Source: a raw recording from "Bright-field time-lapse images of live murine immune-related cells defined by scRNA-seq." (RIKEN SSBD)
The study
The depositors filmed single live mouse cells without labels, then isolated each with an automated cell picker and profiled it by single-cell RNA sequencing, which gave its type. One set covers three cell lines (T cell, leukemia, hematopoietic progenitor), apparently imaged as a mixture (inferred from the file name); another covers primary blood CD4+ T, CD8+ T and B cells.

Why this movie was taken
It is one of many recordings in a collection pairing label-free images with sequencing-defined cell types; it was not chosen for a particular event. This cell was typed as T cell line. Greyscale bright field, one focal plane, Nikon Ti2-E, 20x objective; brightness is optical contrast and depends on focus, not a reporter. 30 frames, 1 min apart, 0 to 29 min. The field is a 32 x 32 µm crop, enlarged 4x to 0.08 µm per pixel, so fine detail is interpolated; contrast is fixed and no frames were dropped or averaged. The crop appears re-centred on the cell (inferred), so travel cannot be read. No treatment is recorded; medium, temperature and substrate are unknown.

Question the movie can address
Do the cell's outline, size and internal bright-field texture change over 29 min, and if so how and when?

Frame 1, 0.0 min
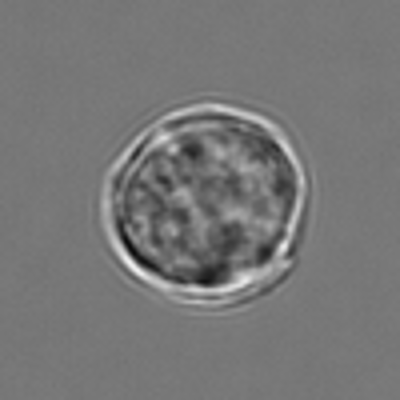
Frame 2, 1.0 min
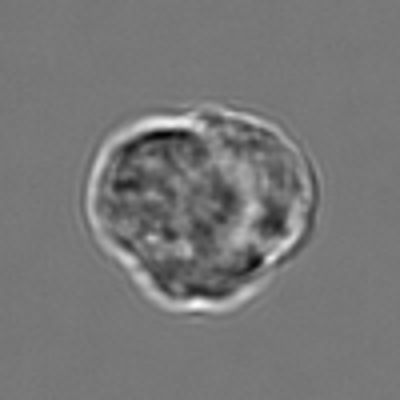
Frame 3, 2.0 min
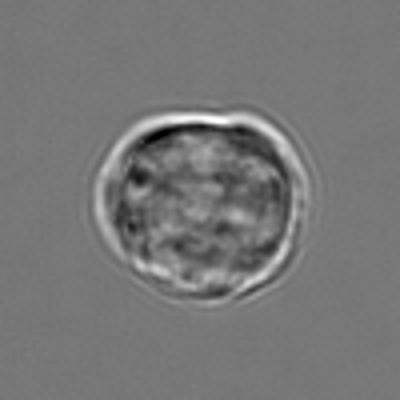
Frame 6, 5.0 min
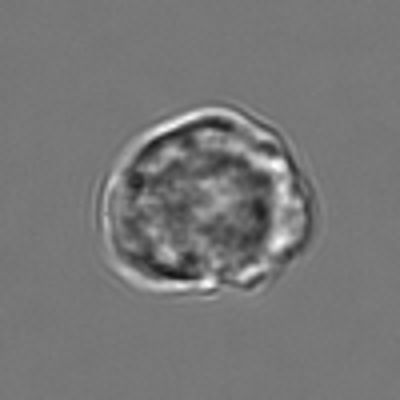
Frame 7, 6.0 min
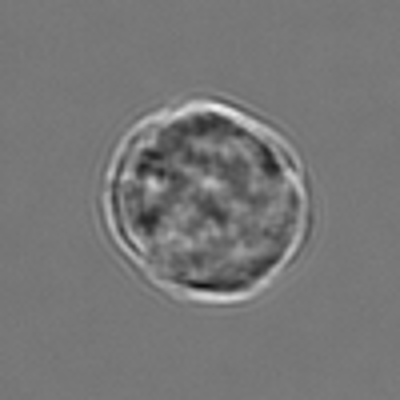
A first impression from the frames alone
Stretched and compact shapes mostly fall on opposite frame parities, and the same parity returns after a break. Seen: the compact frames are largely even minutes (0, 2, 4, 6, 8, 10, 12, 14) and most stretched or bulged ones odd. The order breaks at 16 to 21 min, then even-minute compact shapes return at 22, 24, 26 and roughly 28. Established: pulsed actomyosin contractions with periods of one to a few minutes occur in other cells, and sampling each minute aliases faster cycles. Inference: a cortical oscillator near 2 min, or a faster one aliased, could do this, but so close a lock to the sampling clock also calls for excluding an acquisition cause, such as alternating stage direction, focus, or a mechanical kick at each visit. The summary reports four other cells without alternation, which weakens but does not exclude an instrument cause. Recovery of the same parity has about an even chance of being coincidental.

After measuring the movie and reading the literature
T cell looks rounder and longer by turns
One live mouse T cell (1 of 4 T-line cells examined) filmed once a minute was mostly rounder on even minutes and longer on odd minutes for half an hour; the shape change is real in the images, but its true speed and its cause, biological or instrumental, are untested.

The alternation is real in the images of this one cell. Its cause is untested: that needs faster or uneven filming, a myosin inhibitor, neighbours from plate 6 and timestamps, none available here.

Outlined in all 30 frames, the T-line cell averages 18.6 um long on even minutes and 20.1 um on odd ones. Of 29 successive steps, 26 go the expected way. Shuffling gives such a parity difference 3 to 9 times in 100,000 at every threshold; a rim-based outline agrees more weakly, p 0.01. The 4x enlargement did not create it: at native resolution p is 2e-5. Frames were neither averaged nor dropped according to the record and none is duplicated. One-minute sampling hides the true speed, and the re-centred crop and single plane hide travel and height. The rhythm lapses at 16-21 min; minutes 15-29 alone still favour the same parity, p 0.007.

Only the long axis changes. Texture, solidity and background do not alternate, and neither does cleft depth, which speaks against a constriction ring although some stretched frames have clefts. The rim is slightly brighter in stretched frames, p 0.04, and the interior darker at one depth, p 0.009, 2 of 14 uncorrected bins; the outer fringe is unchanged. A small focus difference is therefore not excluded.

None of five other cells repeats it. The three T-line nulls are informative, since the rhythm is detected when added to their traces; the two leukemia-line nulls are weak. So this is 1 of 4 T-line cells, and a fault particular to plate 6 stays open.

I favour, at about 45%, a rhythmic shape change near 2 min or a faster rate folded down (40 s, 24 s). Against it, at most 4.5% of simulated oscillators of unknown period lock so well to the sampling clock, whereas an instrument or handling effect needs no luck (about 20%). Chance alternation picked out by selection (about 20%) and a tumbling, slightly elongated cell (about 15%) also remain. Tumbling fits the constant short axis; the shared stretch direction speaks against it.

Among papers opened, suspended B cells contract after microtubule loss (PMC2705188) and mouse blastomeres show 80-150 s cortical waves (PMC8982894). I found no report in an apparently untreated T-cell line and no paper for this dataset, but the search covers only titles and abstracts, and the older lymphoblast work was not reachable. At most this is a new case of a known behaviour, in one cell.

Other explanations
(1) Clock-locked instrument or handling cause (alternating scan direction, agitation at each visit), about 20%. For: lock to the sampling clock; shared image axis of stretched frames; the rim is slightly brighter in stretched frames (33.5 vs 42.0 at 0.8-1.2 um inside the mask edge, p 0.04) and the interior darker at 3.6-4.0 um (p 0.009), 2 of 14 profile bins below 0.05 uncorrected. Against: 3 of 3 T-line cells on other plates negative with power; the outer fringe, most sensitive to focus, is unchanged (p 0.17-0.95 in the outermost bins); fine texture (p 0.15), directional gradients and background do not alternate. A small focus change or a mechanical kick is not excluded. (2) Irregular fast shape change that happened to alternate, about 20%. For: picked by eye from many movies and features; second half alone only p 0.007. Against: parity p about 3e-5, any-frequency p 0.001. (3) Tumbling of a slightly elongated cell seen end-on then side-on, about 15%. For: short axis constant while length and area change, axisymmetric volume 5% larger when long (p 0.06); interior has no memory beyond 1 min. Against: clustered stretch axis and varied, clefted shapes. No 3D data, so untested. (4) Interleaved cells or planes, duplicated frames: no duplicates; same-parity interiors no more alike (p 0.71), but this test has little power because the interior decorrelates within a minute. (5) Segmentation or enlargement artefact: excluded by threshold sweep and native-resolution repeat.

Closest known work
PMC2705188 (opened, passages), the nearest: non-adherent cells including suspension-grown chicken DT40 B cells contract vigorously after nocodazole. Same: suspended lymphoid cells, whole-cell shape change. Differs: drug-induced, and the passages read give no period; here no drug is recorded. PMC8982894 (opened, passages): mouse blastomeres show cell-autonomous cortical waves, period 150 to 80 s; pulsed contractions in general 60-200 s. Same: period range covers 120 s. Differs: embryo cells, properly sampled. PMC12148041 (abstract only): stochastic actomyosin waves deform swimming Drosophila fat body cells. PMC4709586 (abstract only): non-periodic actomyosin droplet oscillation. Paluch 2005 and Pletjushkina 2001 are cited in PMC2705188, not found open. Bornens 1989 on periodic activity in microtubule-depleted lymphoblasts is from memory and was not found, a lead only. Left as new: at most a minute-scale shape alternation in 1 T-line cell with no recorded treatment.

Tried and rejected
Threshold sweep and rim outline; native-resolution repeat; parity of background, crop position, texture and solidity, none; directional blur, none; interior similarity by lag: with the rim included a small lag-2 excess (0.282 vs 0.245), gone with interior only, so it probably came from the rim; spike-in power test and correlation between movies (main vs others -0.33 to 0.15; plate-12 pair 0.01, different cell types); rim-asymmetry direction, no pattern; oscillator simulations, at most 4.5%; cleft depth, no alternation, so the constriction reading was dropped. Two other movies show some preferred frequency of their own (any-frequency p 0.012 and 0.015, at slower periods), a warning against reading much into one periodic trace.

